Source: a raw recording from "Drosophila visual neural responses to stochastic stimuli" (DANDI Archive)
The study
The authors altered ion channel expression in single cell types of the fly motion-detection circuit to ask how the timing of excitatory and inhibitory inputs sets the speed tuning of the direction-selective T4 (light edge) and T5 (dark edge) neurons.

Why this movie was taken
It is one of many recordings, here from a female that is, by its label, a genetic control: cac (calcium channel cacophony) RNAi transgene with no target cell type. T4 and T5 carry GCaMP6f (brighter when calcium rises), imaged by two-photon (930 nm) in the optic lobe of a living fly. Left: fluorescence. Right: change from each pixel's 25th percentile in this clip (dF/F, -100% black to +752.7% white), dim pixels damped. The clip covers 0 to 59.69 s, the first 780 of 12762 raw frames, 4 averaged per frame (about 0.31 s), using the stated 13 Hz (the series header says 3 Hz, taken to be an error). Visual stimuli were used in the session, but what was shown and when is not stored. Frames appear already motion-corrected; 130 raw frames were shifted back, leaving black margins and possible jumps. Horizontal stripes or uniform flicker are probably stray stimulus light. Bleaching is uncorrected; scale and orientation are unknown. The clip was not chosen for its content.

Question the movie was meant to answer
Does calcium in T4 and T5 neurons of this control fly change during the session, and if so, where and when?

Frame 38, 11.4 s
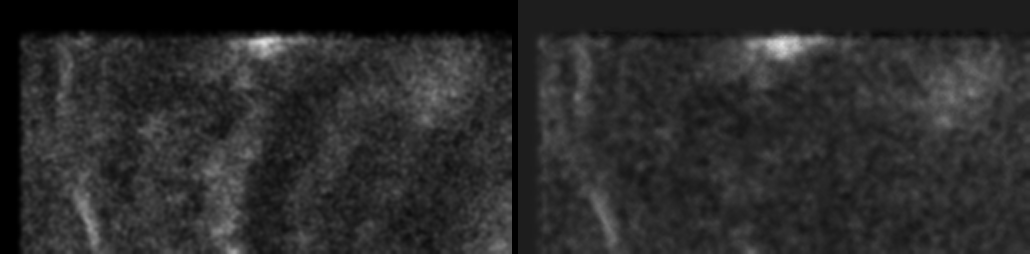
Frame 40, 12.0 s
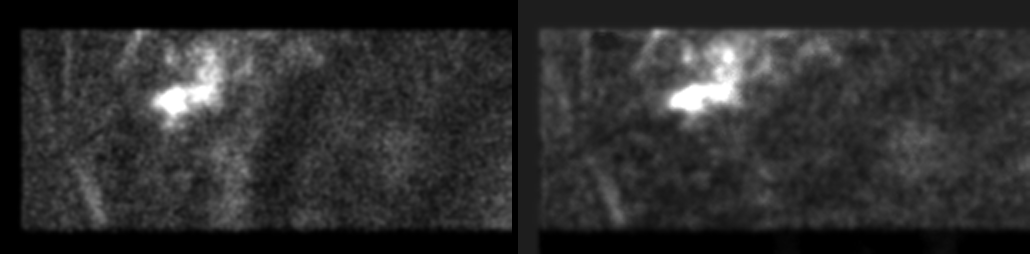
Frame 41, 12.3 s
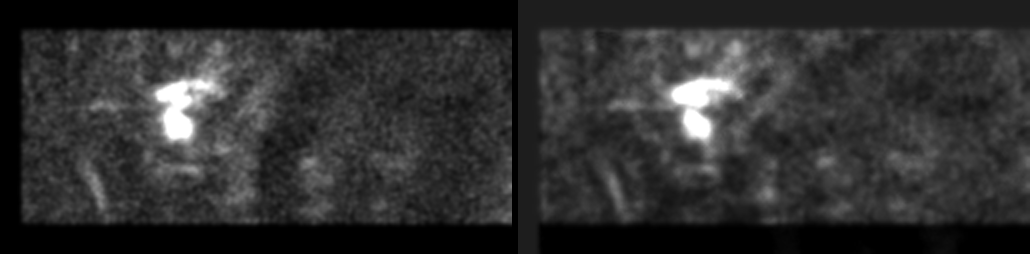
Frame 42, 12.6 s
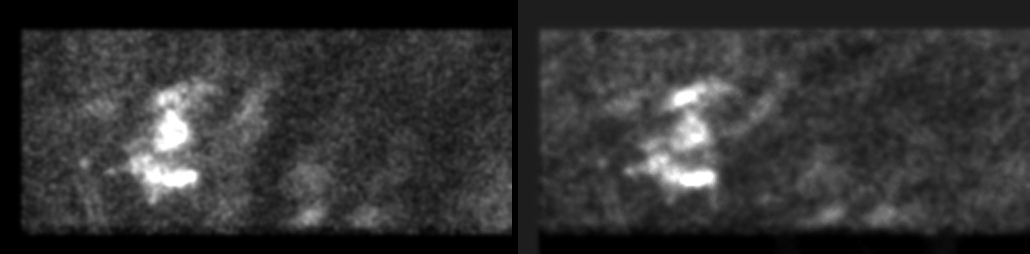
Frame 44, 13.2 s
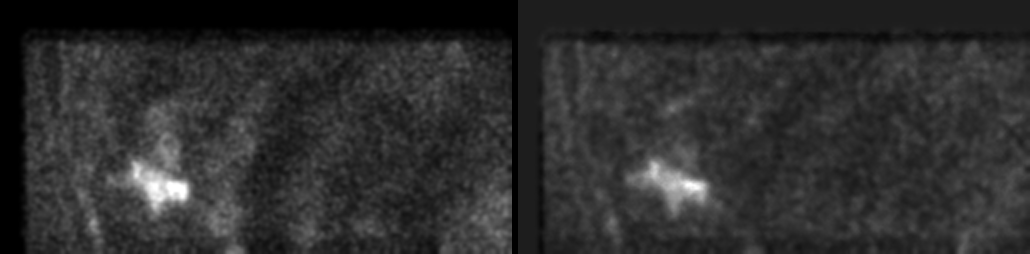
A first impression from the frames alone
Opposite sweep directions mostly light different neighbouring strips. The notes treat the reversal of sweep direction as one map read in two directions. The frames suggest that the active tissue changes too. At 12.0 to 13.2 s the downward sequence runs through three bodies in the arched-arbor column while the adjoining band stays near baseline. The slower downward shift at 32.3 to 33.8 s, unexplained in the summary, is also mainly in the arched-arbor column. The upward sweeps at 35.1 to 36.0 s and 46.5 to 48.0 s run mainly in the band beside the gap. From other work, T4/T5 terminals with opposite preferred directions occupy separate, adjacent lobula plate layers, so the strips could be an opponent layer pair, which I infer because the neuropil is not identified. The downward sweep at 24.0 to 26.2 s lights both strips and is a clear exception. Displacement at 12, 32 to 34 and from 35.4 s could also change which strip is in focus; the 46.5 to 47.7 s sweep is the best registered.

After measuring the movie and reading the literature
Opposite motion sweeps mostly light different neighbouring strips
In three of three flies where two neighbouring strips of motion-sensing nerve tissue could be outlined, upward-travelling calcium waves favoured one strip and most downward waves (4 of 6) favoured its neighbour, which fits the known sorting of opposite directions into separate layers, although the layers and the visual stimulus were not identified.

Tests that could not be run come first: no stimulus log, no layer marker, and only one clip per fly. The visual directions and the identity of the strips are therefore inferred.

T4 and T5 terminals are known to sort by preferred direction into four lobula plate layers, with opposite preferences adjacent. The first reader saw downward and upward calcium sweeps in neighbouring strips and guessed such a pair. The observation holds for most sweeps: 10 of 12 across three flies have the predicted strip preference. Upward sweeps favour the band beside the gap in 6 of 6; downward sweeps favour the farther strip in 4 of 6.

In the main movie the first downward sweep lies in the arched-arbor strip (mean dF/F 2.28 against 0.59), and the two upward sweeps in the gap-side band (up to 1.56 and 1.29). Activity peaks at -118 px from the gap going down and -48 px going up. The signs survive moving the strip borders. The second downward sweep lights both strips, as the reader said.

Measurements against a clean split: the arched strip also shifts downward at 32-34 s, inside what should be the opposite-direction stimulus window, here and in rec_15982399. Counting that whole window brings the main index to about zero. Strip indices in quiet periods overlap several event values, so a bright travelling wave, not the index alone, carries the evidence. The strip-free map correlation is mixed.

Raw-data handling could have contributed but probably did not create it. Frames 38-44 were shifted and cropped, with residual displacement up to 28 px vertically and 12 px horizontally; four-frame averaging can smear a sweep but not move it 70 px sideways. The 46.8-48 s sweep is steadier, with displacement of 4-8 px or less. The excerpt gives too few repeats to measure reliability. An axial shift cannot be excluded, but 2 of 2 other scorable flies repeat the switch at matching times, and in rec_15982399 a strip across the gap carries both directions. Three further movies were not scorable.

Timing is broadly shared across six recordings, with stray light rising and falling on a similar schedule in most, so a visual stimulus is the likely driver. Light-window and dark-window upward sweeps share the gap-side band in 3 of 3 flies, which argues against T4 versus T5 strips.

The nearest paper opened shows cardinal motion lighting separate lobula plate sublayers. The source paper could not be read. What remains is a raw view of a known arrangement, about 80% likely, with nothing new of principle.

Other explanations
1. Focal-plane change or displacement selects the visible strip (about 8% as main cause; likely contributes at 12 s and 32-34 s). For: shifts up to 28 px vertical there; axial shift cannot be measured. Against: horizontal shift (12 px or less in frames 38-44) is far below the 70 px separation; the 46.8-48 s sweep is steadier; 2 of 2 other scorable flies repeat it at matching times; in rec_15982399 a strip across the gap carries both directions, so that plane stays visible.

2. One map read both ways, with amplitude differences between strips but no layer sorting (about 7%). For: echoes in the other strip, the mixed second downward sweep, A's activity at 32-34 s. Against: profile peaks at -118/-48, -84/-30 and -62/about -24 px for down/up.

3. Strips are T4 versus T5 (light versus dark) (about 2%). Against: light-window and dark-window upward sweeps both favour B in 3 of 3 flies.

4. Spontaneous or self-motion activity (about 1%). Against: broadly shared timing in six recordings.

5. Several or diagonal edges per window, mixing layer pairs (about 2% as a separate main cause; could explain the exceptions): untestable without the log.

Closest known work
Nearest opened: PMC5047565 (PLoS One 2016, passages). Same: two-photon imaging of T4/T5 terminals, motion in four cardinal directions lights specific lobula plate sublayers. Differs: known gratings; no wave followed along a sublayer.

PMC5582866 (Haag 2017, passages). States, citing Maisak 2013, that layers 1-4 receive front-to-back, back-to-front, upward and downward T4/T5, so opponents are adjacent. Differs: local apparent-motion stimuli.

PMC13211874 (eLife 2026, passages). T4/T5 terminals sorted using ON and OFF edges in four directions and by layer. Differs: C2/C3 block.

PMC8371135 (passages): no relevant layer result in the passages returned. PMC6361130, PMC7240302: abstracts only. Maisak 2013 not opened.

Left as new: nothing of principle; only the raw-frame view of waves switching strips.

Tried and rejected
Whole-frame registration hit its search limit and is biased by activity; repeated on tissue outside the strips, which gave larger displacements (up to 28 px vertical, 12 px horizontal) than first stated and failed for frames 115-117.

Per-row centre of mass in rec_15983163 gave the opposite sign (ON1 minus ON2 +25.1 px; 20/53 rows) because its window took in bright tissue at the left. The narrower window was chosen after seeing the profiles; signs then survived shifting its borders.

Pixel-map correlations, same direction versus opposite: rec_15982399 supports (0.54, 0.56 versus 0.07-0.32). Main movie does not fully: first/second downward 0.15, but second downward with upward 0.43. rec_15983157: 0.45, 0.47 versus 0.12-0.43, weak support. rec_15982958 (0.40, 0.16 versus 0.07-0.45), rec_15983163 (0.54, 0.06 versus -0.05 to 0.24) and rec_15982497 (0.35, 0.08 versus -0.18 to 0.44) are mixed.

Non-event null windows overlap the first upward index in the main movie, both upward indices in rec_15982399, and the first downward and both upward (from 34.4 s) indices in rec_15983163 (second downward +0.46 against a null maximum of +0.45).

The strip right of the gap in rec_15982399 responds in both directions, so no mirrored opponent pair was shown.

